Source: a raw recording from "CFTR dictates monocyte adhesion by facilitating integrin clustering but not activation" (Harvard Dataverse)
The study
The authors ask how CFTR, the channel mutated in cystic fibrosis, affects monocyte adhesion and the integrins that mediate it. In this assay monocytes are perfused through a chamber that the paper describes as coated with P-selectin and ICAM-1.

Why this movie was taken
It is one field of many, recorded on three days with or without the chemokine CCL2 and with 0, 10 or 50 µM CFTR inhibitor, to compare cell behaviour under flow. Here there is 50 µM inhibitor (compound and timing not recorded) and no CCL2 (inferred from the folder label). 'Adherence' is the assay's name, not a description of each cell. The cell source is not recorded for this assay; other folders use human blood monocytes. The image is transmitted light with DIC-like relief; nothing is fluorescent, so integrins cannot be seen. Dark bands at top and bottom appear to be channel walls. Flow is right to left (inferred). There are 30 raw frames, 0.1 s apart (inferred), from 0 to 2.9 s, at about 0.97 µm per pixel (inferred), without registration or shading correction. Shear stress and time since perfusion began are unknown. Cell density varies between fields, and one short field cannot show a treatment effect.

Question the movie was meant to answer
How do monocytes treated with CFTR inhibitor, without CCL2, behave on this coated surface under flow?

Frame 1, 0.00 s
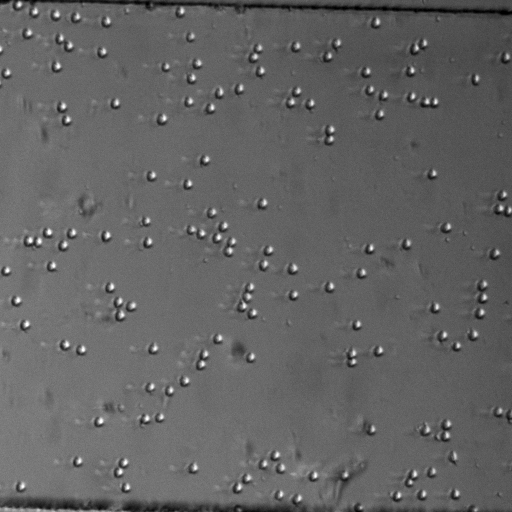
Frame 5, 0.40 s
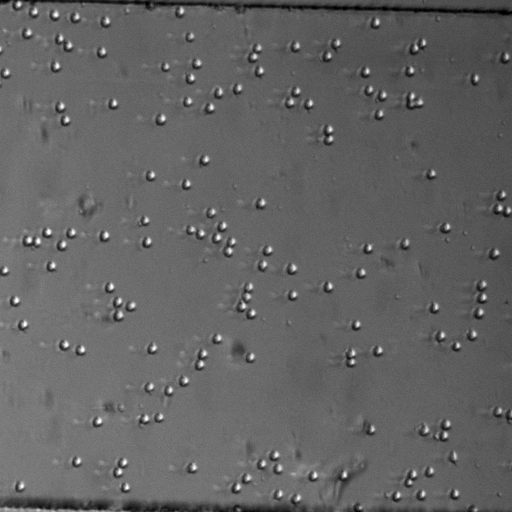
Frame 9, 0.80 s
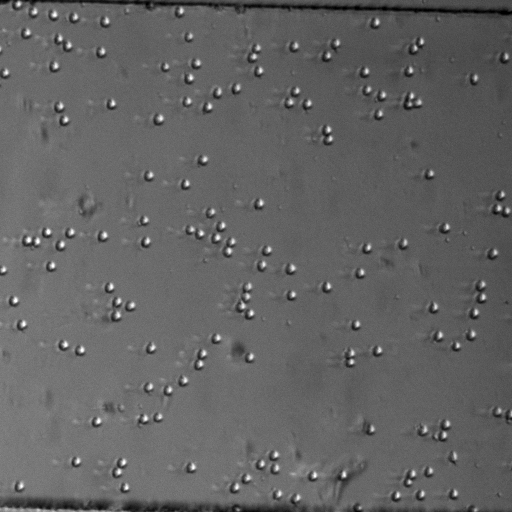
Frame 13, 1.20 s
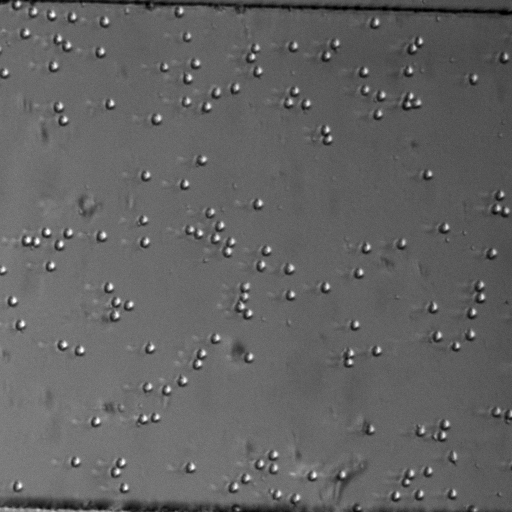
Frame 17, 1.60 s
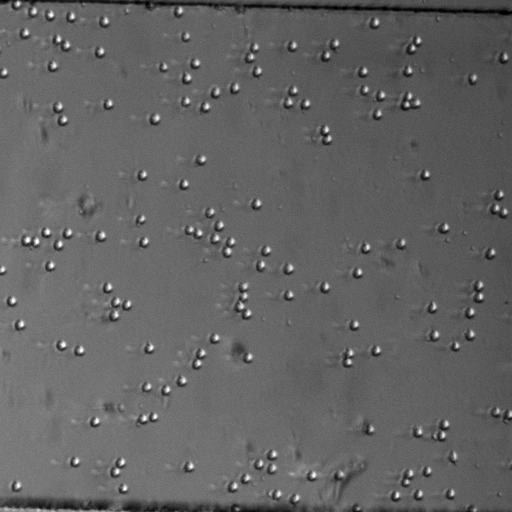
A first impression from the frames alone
Isolated monocytes seem to roll about twice as far as those in the loose chain. Seen: reading positions by eye from the 0.00 and 2.90 s close-ups, about eight well-separated cells advance roughly 6 to 13 µm, while members of the central chain advance roughly 3 to 6 µm. There are exceptions in other clusters. The notes treat neighbours as not imposing a shared speed, which can hold for single pairs while crowding still lowers average speed. Inference, three possible causes: neighbours shield each other from flow and lower the drag on each cell; a patch richer in P-selectin or ICAM-1 both gathers and slows cells; or a slow cell collects others behind it. The chain could be a footprint of coating or a self-made traffic jam.

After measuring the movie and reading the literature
Lone rolling monocytes are not twice as fast
One loose group of nine rolling monocytes really is slower than the cells around it, but in six fields lone cells were at most slightly faster than crowded ones (about 10% on average, possibly none), and one group this slow could have arisen by chance.

The tests that could name a cause cannot be run here: coating and flow are not imaged, and in 2.9 s cells move less than about one diameter. What can be counted is whether isolated monocytes roll faster. A twofold difference is found in 0 of 6 fields.

The local fact behind the claim is right. Nine cells in the upper central chain moved 2.2-6.0 µm (mean 4.2), against 7.0 µm for 23 other cells of the region and 8.7 µm for five well-isolated ones. The chain is slow in both halves of the movie. Template matching confirmed the tracks and clean surface marks did not move.

The generalisation fails, first in the same movie. Another chain of ten averaged 6.7 µm and a stack of four 7.3 µm, both normal. Over the field, the isolated/crowded ratio is 1.01 (95% interval 0.76-1.32), slow chain included. My draft compared isolated cells with crowded cells from which the slow chain had been removed, which favoured my reading.

Could chance make such a chain? Shuffling speeds over positions gives an equally slow group of nine in 13% of trials and one slow in both halves in 11%; the slowest group that the scan itself finds gives p=0.06. This is compatible with chance but not proof of it, so I lower chance to about 65% and leave about 20% for a local patch of coating. Each cell's speed over half the movie only weakly predicts the other half (0.10-0.38), so a 3 s excerpt can itself produce groups that look slow.

In five more fields, three with inhibitor and two without, the ratio is above 1 each time, but its interval excludes 1 only once, with five isolated cells. The pooled ratio is 1.10 (0.99-1.23), and 1.09-1.13 leaving out any field. The test would have detected a 1.6-fold difference every time. Against a simple null, speed falls weakly with the number of neighbours within 40 px (rho -0.10, p=0.007), whichever field is left out. This fades by 80 px, several radii were tried, and cells were treated as independent.

The cause of that remainder is untested. Shared drag is known for close pairs (PMC3281875); an upstream neighbour is marginally associated with slower rolling (p=0.05), as shielding or followers would both predict. Near neighbours barely share speeds (0.10 within 18 px, p=0.098; 0.02 within 25 px).

The dataset record says nothing about spacing; the paper could not be opened. I conclude that one slow chain was seen, twofold slowing by crowding is rejected in the six fields, and a slight association remains possible.

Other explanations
(1) A ligand-rich patch under chain A (about 20%). For: slow in both halves; scan p=0.06; weak speed correlation within 18 px. Against: Moran's I within 40 px 0.08, p=0.27 here; no positive correlation at 25 px pooled. Not tested: coating. (2) Shielding from flow (about 7% for chain A; a candidate for the pooled 10%). For: drag on two close spheres is lower than on one (PMC3281875). Against: the stack and lower chain roll at normal speed; a downstream neighbour (p=0.97) or lateral one (p=0.38) is not associated with slower rolling. Not tested: flow around cells. (3) Slow cells collect followers (about 5% for chain A; a candidate for the pooled 10%). For: cells with an upstream neighbour are marginally slower (p=0.05), which shielding would also predict. Against: chain A lies oblique to the flow. (4) Drift, tracking or position (about 3%). Against: static marks, template matching, and position and contrast terms in the regression were null while log distance kept a slope of 0.10±0.04.

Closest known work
PMC3281875 (opened, passages): side-view velocimetry and simulation of a leukocyte and a tumour cell; says drag on each of two close spheres is lower than on an isolated one, and drag falls in the aggregate. Same: a neighbour alters drag near a wall. Differs: one mixed pair, adhesion rather than rolling speed. What is left as new here: nothing established, only a possible 10% association. PMC5663538 (opened, passages): rolling persistence of many cells on selectins; no neighbour analysis in the passages seen. PMC13685610 (opened, passages): later paper citing the CFTR result as its authors' own; none in the passages seen. PMC4928115 (abstract only): tether breaks cause forward microjumps on P-selectin, consistent with noisy short-term speed. Untested lead from memory: work by King and Hammer around 2001 on hydrodynamic interactions among rolling cells, not returned by my searches.

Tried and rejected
Rejected as causes of the local difference: drift, tracking error, position in the channel, cell contrast. Measurements against my reading: slow in both halves; scan p=0.06, both-halves scan p=0.041 in field 7, pair correlation within 18 px 0.10 (p=0.098), ratio 1.30 (1.13-1.52) in NA field 3; neighbour count and speed rho -0.31 (p=0.013) in 50 µM field 7 and -0.16 (p=0.006) in NA field 3. An odd result: neighbours in NA field 1 are anticorrelated (Moran's I -0.40, p=0.016), and pairs at 50-100 px weakly so (-0.028, p=0.047). EXCERPT AND SELECTION: no projection or averaging is involved, but the 3 s excerpt makes each speed noisy and could by itself produce a slow-looking group. Tracks under 25 frames, cells near edges and those below 0.2 µm/s are left out of the field tests; with arrested cells kept, the 40 px count gives rho -0.09, p=0.015. Short tracks are few (0-6 per field) except 26 in NA field 3. Not run: same cell before and after neighbours leave, later cells at the same spot, coating map, CCL2 fields, other days.

